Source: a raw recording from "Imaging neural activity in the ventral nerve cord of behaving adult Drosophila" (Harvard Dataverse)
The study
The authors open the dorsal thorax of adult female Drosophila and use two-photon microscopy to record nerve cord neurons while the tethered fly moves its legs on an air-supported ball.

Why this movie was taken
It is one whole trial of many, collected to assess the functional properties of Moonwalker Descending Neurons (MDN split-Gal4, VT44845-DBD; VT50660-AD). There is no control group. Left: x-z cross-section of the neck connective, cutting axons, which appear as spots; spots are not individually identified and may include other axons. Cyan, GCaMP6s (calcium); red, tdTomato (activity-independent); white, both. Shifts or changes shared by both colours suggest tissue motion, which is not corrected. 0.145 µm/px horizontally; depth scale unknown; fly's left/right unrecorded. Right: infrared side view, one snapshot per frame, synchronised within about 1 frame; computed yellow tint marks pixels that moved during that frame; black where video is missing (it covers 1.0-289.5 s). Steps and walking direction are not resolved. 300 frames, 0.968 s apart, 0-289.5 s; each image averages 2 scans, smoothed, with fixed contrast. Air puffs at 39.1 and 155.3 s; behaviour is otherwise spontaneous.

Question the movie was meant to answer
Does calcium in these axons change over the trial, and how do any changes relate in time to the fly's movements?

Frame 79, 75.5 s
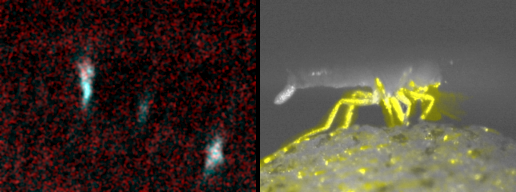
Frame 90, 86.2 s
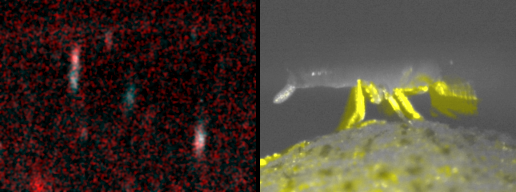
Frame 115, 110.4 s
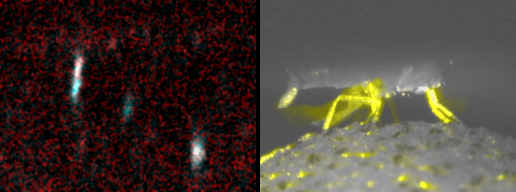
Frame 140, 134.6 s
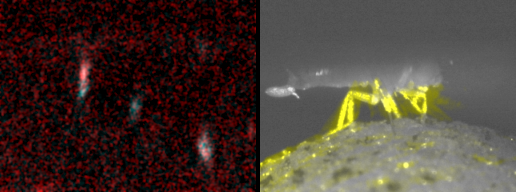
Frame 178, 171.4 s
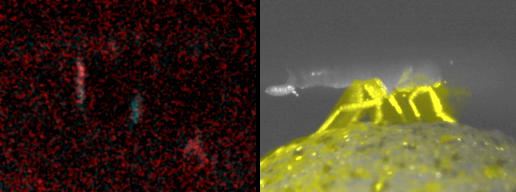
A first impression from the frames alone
Paired axons take up calcium while the fly stands motionless, seconds before the next leg movement. Frames: at 107.4-109.4 s and again at 139.4-142.3 s the legs are planted and the ball is still, yet GCaMP6s rises against tdTomato in both axons with steady profiles, and the middle profile does not follow. Leg movement is next seen about 3 s later: first a hind-leg sweep that opens a long hind-leg bout, then stepping. Known: MDNs are usually described as command neurons whose activation drives backward walking. Inference: the firing may be preparatory or below the threshold for stepping, or the nerve cord may be gating the command. The 3 s delay is long and two cases could be coincidence. Small movements hidden from this side view are another possibility.

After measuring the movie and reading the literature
Backward-walking nerve cells sometimes active at standstill
In 5 of 10 brief standstills in two flies, nerve fibres thought to command backward walking were brightening with calcium while the legs and ball were nearly still, and in one of them the signal stayed high for about 10 seconds, but the other five standstills showed no rise.

Moonwalker descending neurons (MDNs) make a fly walk backwards when activated. The first reader saw calcium rise in both bright axons while the fly stood, and suggested preparation or a command that is gated or too weak to cause steps.

The two rises are real. In trial 1628 the ratio at least doubles in both axons over frames 110-115 and 145-150, with at most 1.3% of behaviour pixels moving in frames 112-114 and 146-148, and without a rise in the middle spot. They begin as the previous action ends. Alone they are weak evidence (p=0.07).

Across four movies from two flies, 5 of 10 standstills show a rise: 2 of 2 in 1628, 0 of 3 in its sister trials, 3 of 5 in the other fly, 0502. The pooled excess is p=0.016, but it disappears without 0502 (p=0.39) or if calcium is moved one frame later (p=0.15). Calcium rises further when movement starts (p=0.005), and only 9 of 43 broader walk-stops show a rise. So halting is not a general trigger, and I withdraw stop-locking as an argument against preparation.

The strongest single case is in 0502. The fly stands for 28 frames, about 23 s. Both axons brighten at the stop, hold a plateau, then decline before movement resumes. After nine frames 83% of the level remains, against 7-19% after four other peaks in that trial, which implies continued firing. In another standstill calcium climbs while successive images shift by a tenth of a pixel at most.

Could imaging or processing make this? Averaging two scans and smoothing blur time by about a frame, not for seconds. Clipping would hide, not create, a rise. Settling tissue is a real concern: in 0502 the middle spot rises at all four tested stops. Yet at frames 286-291 the middle spot rises and MDN green stays low with level tdTomato, and red alone shows no significant stop effect (p=0.18).

The nearest paper is the source itself, which ties MDN activity to brief backward walking. Slow ball creep toward the head end accompanies two of the 0502 rises, so a backward push may explain onset, but not the plateau. Larval and adult work linking MDN to the stop-neuron Pair1 (PMC6097840, PMC8298091) makes a brake plausible; nothing here tests it. Isometric force or hidden head movement remains possible. I found no print report of natural adult MDN activity at standstill.

What remains: MDN calcium can be raised, once for many seconds, without visible stepping. Full-rate video and ball sensors across all MDN trials would decide how common this is.

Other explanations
1. Backward push or creep at the halt, the published MDN role plus slow GCaMP decay, about 20%. For: at 0502 frames 55-57 and 84-85 the ball creeps toward the head end (11.2, 2.9, 1.7; 1.1, 1.8 px) as calcium rises (sign checked synthetically; head end inferred from the grooming front legs). Against: no creep at 24-28 or from 88; the 1628 frame-114 shift is opposite; many anterior shifts elsewhere go with falling calcium. It may explain onset, not the plateau.
2. Preparation for the next movement (first reader), about 10%. For: calcium also rises further when movement starts (0.27, p=0.005), so stop-locking is not stronger than start-locking; in 1628 movement follows in 3-4 frames. Against: at 0502 frames 83-110 calcium fell by more than half before movement resumed; in 1650 the rise waits for movement itself. The start test measures calcium after onset, so it does not show anticipation. Not properly testable with 10 standstills.
3. Tissue settling or focus, about 5% as sole cause: see middle-spot result above; contributes in 0502 but fails at 286-291 and in 1628.
4. Chance overlap with spontaneous transients, about 5% overall, quite possible for the two 1628 events alone (p=0.07).
5. Hidden movement (head, proboscis, far legs, isometric force): not excluded by this view; it would change the meaning of 'still', not the calcium result.

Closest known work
Nearest: PMC6197219 (opened), same data: MDN activity tied to brief backward walking. Left as new: 5 of 10 standstills with MDN rise and one long plateau.
PMC6097840 (opened by passages): larval MDNs drive backward crawling and halt forward crawling via Pair1; MDNs active in backward rather than forward crawling. Larval; no MDN activity at natural standstill found; it suggests pauses without backing use MDN-independent input to Pair1.
PMC8298091 (opened by passages): MDN and Pair1 remain partners in adults; Pair1 activation makes flies pause. No MDN recording found.
PMC13001486 (opened by passages): with Inx8 knocked down, MDN activation makes flies pause; induced, not spontaneous.
PMC7710706 (opened by passages): MDN proposed to switch a resting or forward-walking state to backward walking; artificial activation.
PMC11446846 (opened by passages): halting neurons; MDN used as a backward-walk driver.
PMC9605690 (opened by passages): very few descending neurons encode resting; backward walking not analysed.
PMC6135764 (abstract only): DNp09 and freezing.

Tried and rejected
'MDN is high whenever still': rejected, 5 of 10 show no rise.
'MDN switches on at halts' (my earlier reading): not supported in general; 9 of 43 broader walk-stops rise, 3 of 5 in 0502 but 6 of 38 in the other fly.
'Rises are stop-locked rather than start-locked' (my earlier reading): not supported as a group result; the start test is also significant (p=0.005).
Middle spot as negative control: holds in 1628, fails in 0502.
Ball direction as predictor: inconsistent, Spearman -0.13, 0.08, -0.37, 0.31 in four movies; only slow shifts trackable.
First registration script failed on an argument, rerun. Not possible here: full-rate video, ball sensors, the remaining trials, graded activation.

